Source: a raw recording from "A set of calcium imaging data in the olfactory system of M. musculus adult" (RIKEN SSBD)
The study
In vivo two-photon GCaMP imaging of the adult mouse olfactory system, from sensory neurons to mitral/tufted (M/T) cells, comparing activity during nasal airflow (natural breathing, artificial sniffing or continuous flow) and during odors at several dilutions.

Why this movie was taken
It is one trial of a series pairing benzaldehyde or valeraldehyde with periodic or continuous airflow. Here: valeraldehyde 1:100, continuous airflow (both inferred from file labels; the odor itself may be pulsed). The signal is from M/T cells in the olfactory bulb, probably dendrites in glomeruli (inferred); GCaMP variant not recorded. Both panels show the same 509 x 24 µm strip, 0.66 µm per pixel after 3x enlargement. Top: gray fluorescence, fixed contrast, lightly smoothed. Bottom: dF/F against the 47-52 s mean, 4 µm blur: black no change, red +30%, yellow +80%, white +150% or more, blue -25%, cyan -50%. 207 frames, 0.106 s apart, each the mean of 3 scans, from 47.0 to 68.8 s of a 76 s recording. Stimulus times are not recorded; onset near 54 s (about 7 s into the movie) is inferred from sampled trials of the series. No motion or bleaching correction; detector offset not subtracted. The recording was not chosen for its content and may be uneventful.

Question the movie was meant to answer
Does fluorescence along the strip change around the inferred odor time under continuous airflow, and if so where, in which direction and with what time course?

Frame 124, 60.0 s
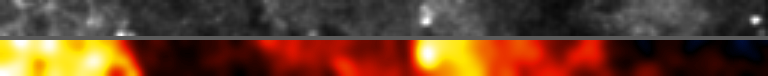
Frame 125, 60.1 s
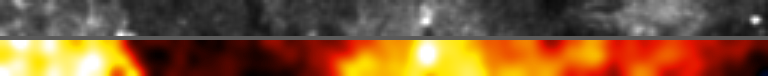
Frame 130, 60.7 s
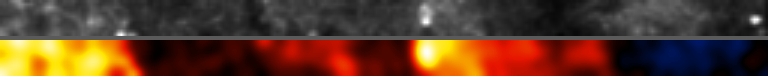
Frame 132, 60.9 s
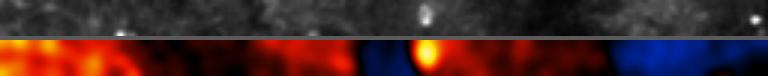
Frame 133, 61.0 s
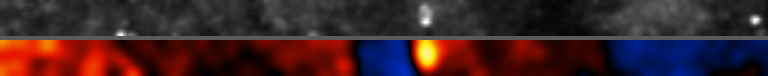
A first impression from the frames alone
A territory that peaks in the troughs of its neighbours' bursts. This half rises to only about 20% above baseline, and does so while the adjacent middle unit is falling. It is clearer at 57.6, 59.4 and 60.0 s than at 60.1 s. It holds its excess at 60.9-61.3 s, when the middle unit is already below baseline. Repetition in most cycles makes noise unlikely. Inferred explanations are late sensory input, inhibition during each burst followed by release, or slow calcium in dendrites that only pass through. Opposite phases in neighbouring glomeruli could carry timing information about an odor pulse.

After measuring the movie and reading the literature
One glomerulus brightens between its neighbours' odor bursts
In a living mouse's olfactory bulb, in 2 of 2 recordings of one odor, one weakly responding patch dimmed during each of ten bursts of its neighbours and brightened in the gaps; brief suppression by each odor pulse fits best, but its cause was not tested.

In this strip of mouse olfactory bulb, one weakly responding territory brightens when the units around it fade. That was so in 20 of 20 cycles, from 2 of 2 valeraldehyde trials with continuous air. It is one territory in one field, presumably one animal.

Not tested: the cause. There is no pharmacology, no imaging of sensory input and no airflow trace. The odor must have been pulsed, since air is labelled continuous yet the response comes as ten bursts 0.601 s apart (inference).

The observation holds. The rhythm is 9 to 15 times the largest value found outside the train. The territory trails the middle unit by about 0.37 s and so peaks as the next burst begins. It opposes most of the active strip, not only its neighbour. It ends at borders that match an evenly filled block in benzaldehyde. Spill-over has the opposite sign, and correcting for bead position leaves the effect. The weak unit to the left and the gap have small negative slopes too, so a minor shared dip is possible. Averaging three scans, cropping and normalising cannot create it: the same processing gives nothing before or after the train, and raw intensity shows it.

For the cause, the end of the train helps. The territory loses about 0.3 dF/F after every burst onset, but not when the eleventh burst fails to come, in both trials. The five in-phase units give positive values in 59 of 60 bins of that comparison, so it does not produce false suppression readily. This favours a slow excitation cut back by each pulse. 

Three results weaken that. A purely positive late response still explains 84% and 73% of the variance, against 89% and 85% with suppression allowed. The first pulse produces hardly any dip. And an odor-off response or altered airflow at the end could imitate the missing fall. I put pulse-locked suppression at 65%. Whether it comes from other glomeruli, from within this one or from sensory neurons is open; glutamate imaging elsewhere found suppressed calcium usually matched by reduced glutamate.

The pattern did not carry over unchanged to the other four movies. With periodic air the territory is delayed, not antiphase. With benzaldehyde it is strongly excited; it and three other units dip after pulses, but the left unit does not.

The nearest opened paper reports phasic inhalation-linked suppression in single mitral and tufted cells. What remains is this glomerular example and the omitted-pulse comparison. The likely source paper could not be opened and may plot it.

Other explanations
1. Late sensory or polysynaptic input without suppression (about 20%). For: first rise 0.4-0.5 s after onset; non-negative kernel R2 0.84 and 0.73. Against: it misses the missing fall after the train, and its kernel needs two peaks, near 0.7 and 1.2-1.4 s. 
2. Odor-off response, rebound or airflow change at train end (about 10%). For: not excluded by any record. Against: the last peak is no larger than train peaks (0.38-0.39 vs about 0.4). 
3. Slow calcium in passing dendrites or neuropil spill-over (under 3%). Against: spill-over is in phase. 
4. Motion, focus or detector sag (about 2%). Against: shift SD 0.07-0.09 native px, bead-position control, sharp borders. For: weak negative slopes in L and gap.
5. Processing. The movie is a cropped time window of a single-plane strip; each frame averages 3 scans (0.106 s), with smoothing and fixed contrast. Averaging could alias a fast heartbeat, but that would also appear outside the train, where the null is flat. No projection is involved; the excerpt includes the whole train. dF/F normalisation cannot invert phase, and raw-intensity fits show it too.

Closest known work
Nearest opened: PMC6597857 (passages read). Two-photon calcium in mitral and tufted cells, artificial inhalation: 8 of 93 mitral and 5 of 240 superficial tufted cell-odor pairs show phasic inhalation-linked suppression, and detection depends on baseline activity. Same: phase-locked suppression. Left as new: a weak glomerulus peaking between bursts in labelled continuous air, and the omitted-pulse comparison. 
PMC8059884 (passages read): glutamate imaging, suppression 7.2% and biphasic 3.5% of glomerulus-odor pairs; calcium suppression nearly always matched by glutamate suppression, which speaks against direct lateral inhibition of M/T cells. 
PMC12236928 preprint (passages read): M/T cells of late glomeruli suppressed by early ones for over 180 ms; single sniffs, mapped inputs. 
PMC8127944 (passages read): glomeruli under plumes; no antiphase found in the passages. 
PMC7378796 (passages read): sniff-locking. 
PMC3610170 (passages read): sniff-driven variability. 
PMC6474342 (Economo 2016, selective inhibition among glomeruli): could not be opened.

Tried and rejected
Bleed subtraction to remove the lag: it persisted. Motion: not enough. 'A positive late kernel cannot explain P': dropped, since it fits most of the variance. First-pulse dip as proof of inhibition: only marginal. 'Opposite to M only': rejected. 'General suppression in the strip': narrowed. In benzaldehyde L, N, Rt and P show negative train-minus-omitted values in 2 of 2 trials, but A does not and M is barely modulated, and L and N lack dips in the first three cycles. For benzaldehyde P no linear kernel works (R2 about 0.3), so it is not evidence for the mechanism. Rt there is plainly suppressed (R2 0.94-0.95 sign free, 0.10-0.26 non-negative), a positive control. 104 has motion (mean 0.67 px; bead x vs P r -0.81).

